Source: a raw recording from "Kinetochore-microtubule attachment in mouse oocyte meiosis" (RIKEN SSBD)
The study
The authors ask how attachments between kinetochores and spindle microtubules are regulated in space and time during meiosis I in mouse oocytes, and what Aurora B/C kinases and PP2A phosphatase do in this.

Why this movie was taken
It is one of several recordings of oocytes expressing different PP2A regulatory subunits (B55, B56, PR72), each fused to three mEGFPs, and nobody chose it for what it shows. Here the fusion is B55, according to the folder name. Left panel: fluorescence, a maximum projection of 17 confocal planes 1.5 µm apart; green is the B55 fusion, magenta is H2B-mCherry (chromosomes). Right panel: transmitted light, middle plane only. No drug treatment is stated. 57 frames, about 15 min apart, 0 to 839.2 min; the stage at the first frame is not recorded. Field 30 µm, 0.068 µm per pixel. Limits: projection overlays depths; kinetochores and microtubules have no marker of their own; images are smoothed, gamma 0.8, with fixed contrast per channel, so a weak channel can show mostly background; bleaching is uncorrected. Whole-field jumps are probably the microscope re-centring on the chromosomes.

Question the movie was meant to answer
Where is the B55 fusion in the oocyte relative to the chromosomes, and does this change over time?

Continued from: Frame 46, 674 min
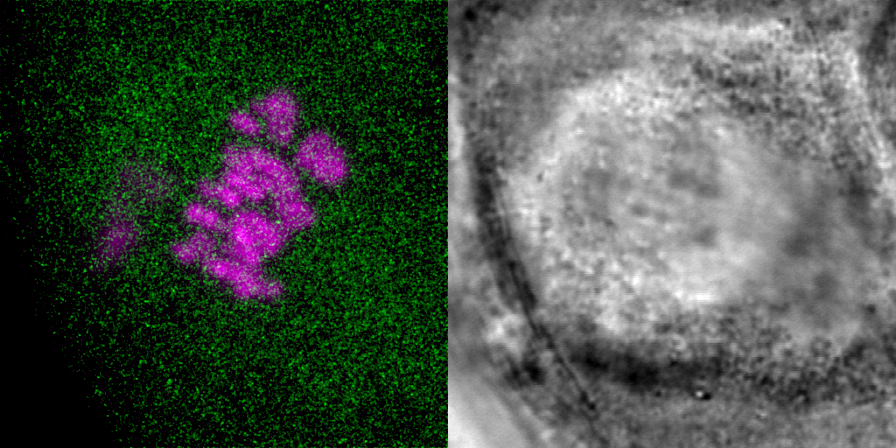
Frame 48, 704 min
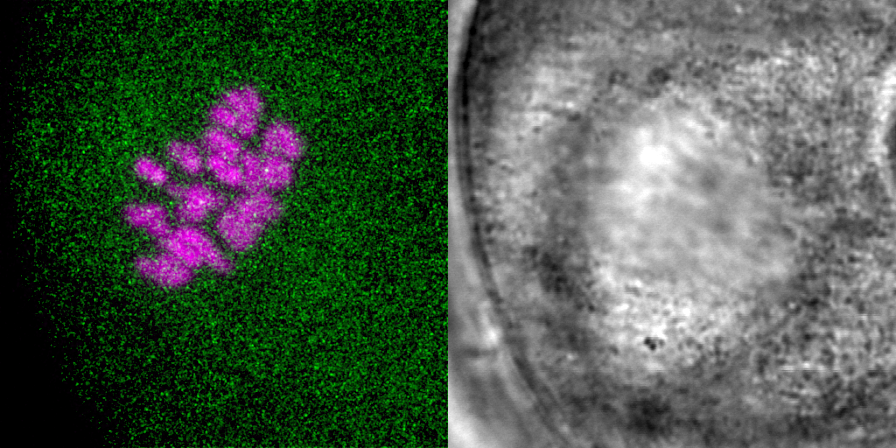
The oocyte still holds its main chromosome group together, probably as a metaphase II plate, and its spindle has probably tilted out of side view. By 689 min the group was at its narrowest, about 14 by 9 µm, with rods lying parallel across a slanted plate and fine streaks running lengthwise through an elongated organelle-poor zone, as expected of a spindle seen from the side. By 704 min the group had widened to about 10-11 µm with little change in length, and roughly a dozen bodies stand apart. The zone became rounder over the same 15 min, and granular cytoplasm now separates it from the oocyte's edge. This favours a plate turning face-on over any new separation, and no two sets are visible.

The faint set nearer the edge almost vanished by 689 min and is gone by 704 min. It probably left the imaged depth as the spindle turned, as a discarded set in a polar body could; no approach to the main group was seen.

B55 is slightly dimmer on the chromosomes than around them. The broad brightening beside the group, on its cortical side, still does not trace chromosomes or a pole.

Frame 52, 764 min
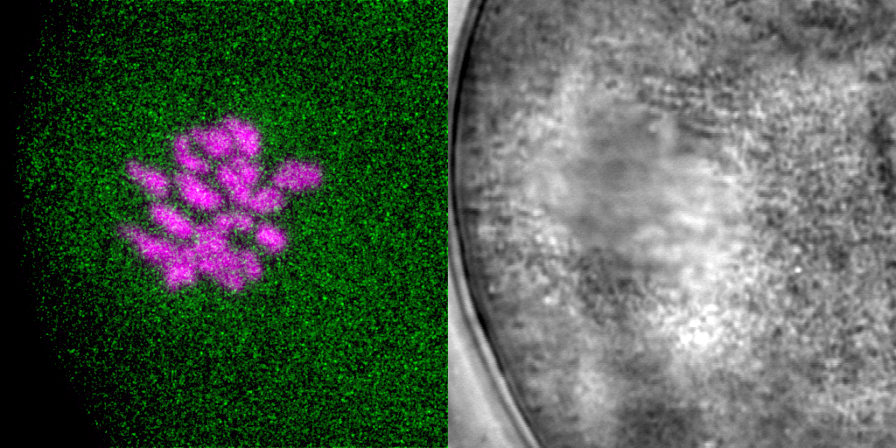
The oocyte keeps its chromosomes together as a single plate that has turned more face-on and loosened, without dividing them. The group became rounder, from about 14 by 10-11 µm to about 14 by 12 µm, mostly by 734 min, when rods began to project from its rim. After that, neighbours mainly shuffled. About 15-20 bodies can be told apart, many elongated and roughly parallel, as they would be if opposing microtubule pulls stretched them along a tilted spindle. Weaker alignment could also open the gaps, but no two sets appear.

The faint set has not returned in any frame. A plate that neither divides nor disperses fits metaphase II arrest, in which an unfertilised egg waits. Its chromosomes cover about 80-87 µm², well below the 110-130 µm² of the bivalents in meiosis I, as a single set of dyads would. Metaphase I, about 12 h after envelope breakdown, would be long delayed; without a visible polar body the stage is probable, not proven. The group stays several micrometres from the oocyte's edge, with granular cytoplasm between, so it is not closing on that cortex.

B55 remains diffuse, without enrichment on the well-separated chromosomes.

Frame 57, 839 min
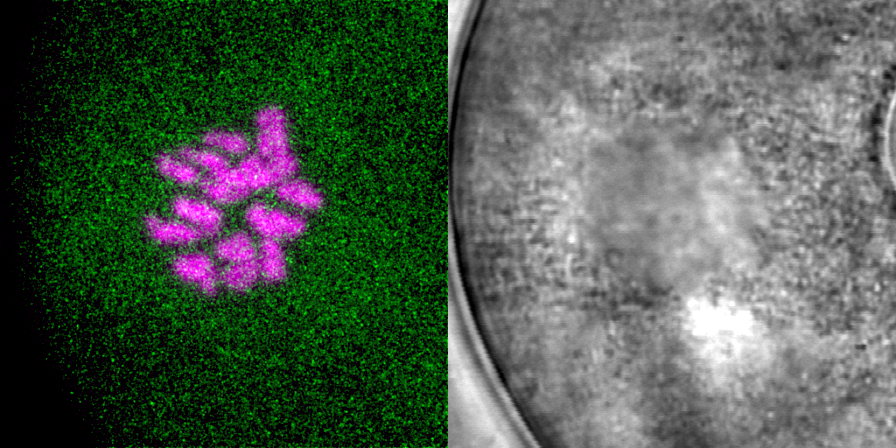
The oocyte ends the recording with its chromosomes still in one plate, probably at metaphase II and seen obliquely, with no anaphase visible. The plate is dynamic: elongated bodies lay in roughly parallel rows at 779 min, and one at the rim stood apart before regaining close neighbours by 794 min. Another then sat apart on the cortical side until 824 min and drew in by 839 min, as the group went from about 13.5 to 12 µm across. Such reversible excursions suggest that microtubules hold the chromosomes near the spindle equator without fixing their spacing, though spindle rocking could contribute. The gap crossing the group at 824 min partly closed, so it was not segregation. A stable plate for three hours is what an unfertilised egg would show; delayed metaphase I is less likely but not excluded, since no polar body is in view.

Across the recording, B55 clearly changes compartment only once, entering the former nucleus at envelope breakdown. Afterwards it shows no convincing enrichment at chromosomes, although small kinetochore pools could lie within the noise. It is now roughly a quarter brighter around the plate than 5-10 µm away, without tracing the chromosomes; the organelle-poor spindle zone holds more cytosol, which could explain this.

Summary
In prophase arrest, the nuclear envelope separates the oocyte's chromatin from most cytoplasmic B55 (0 min). The envelope broke down between 15 and 30 min, B55 mixed in, and the chromatin condensed. The bivalents spread into a ring by 90-165 min, then filled its interior between about 195 and 300 min while the rim drew in slightly. Microtubules probably pushed them outward and then gathered them across the spindle. Their disc kept tightening to 405 min, and tilting complicated the view to 480 min. Anaphase I probably followed: the group stretched along the spindle from about 11 to 17 µm by 495 min, and at 510 min one compact set with half the chromosome area remained in view. This set stayed compact to 584 min, scattered at 599 min in what looks like prometaphase II, and formed a plate by 644 min. A second, denser mass beside it at 614 min, probably the discarded set, faded by 689-704 min. The plate then shuffled until 839 min without dividing, as in metaphase II arrest. No polar body boundary was seen, so failed alignment in a delayed meiosis I is less likely but not excluded.

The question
The movie answers this partly. B55 is largely outside the nucleus at 0 and 15 min, has mostly entered by 30 min and is even across the former nucleus by 45 min. This is the only clear change of compartment. Afterwards its signal on the chromosomes is no higher than just around them, roughly 0.85-1.04 times where shading is mild, including the well-separated bivalents at 120 and 300 min and the late plates at 764 and 839 min. In a sister oocyte carrying B56 instead, the same ratio reached about 1.2 on the late chromosomes, so enrichment of that size would have shown. Dimness at 300 min follows the granular body, so shading explains it better than relocation. From 524 min B55 is broadly brighter around or beside the chromosomes, without marking them or a pole; cytosol-rich spindle space or optics may explain it. Noise, projection and the absence of a kinetochore marker mean that small or brief kinetochore pools cannot be excluded, nor can B55 activity be judged.

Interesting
First, the oocyte probably completed anaphase I largely out of view. Its chromosome area fell from about 153 to 78 µm² at 495-510 min, and compaction, scatter and a new plate followed in order and at about the times known from other mouse oocytes (PMC6680117). A sister B55 oocyte did the same after visibly separating its homologs. I am fairly confident, but a field jump coincided. Deeper stacks with labelled kinetochores, microtubules and membrane would settle it.

Second, the ring filled between 195 and 300 min while its outline shrank only from about 21 by 19 to 19 by 17.5 µm. Bivalents may therefore congress individually from a prometaphase belt, with a modest closing of the belt as a whole. Confidence is moderate, because a turning spindle could mimic this. Three-dimensional tracking with labelled spindle poles, and inhibition of the kinesin CENP-E, would test it.

Third, B55 was kept out of the nucleus before breakdown. In other cells B55 is cytoplasmic, and a current model has Greatwall and Cdk1 activated in the nucleus away from it (PMC9465306). The same separation might protect nuclear Cdk1 substrates here. I am confident of the depletion, but the function is a guess, since the triple mEGFP tag may itself block entry. Comparing free triple mEGFP, smaller tags, endogenous B55 staining and nuclear-targeted B55 would test it.

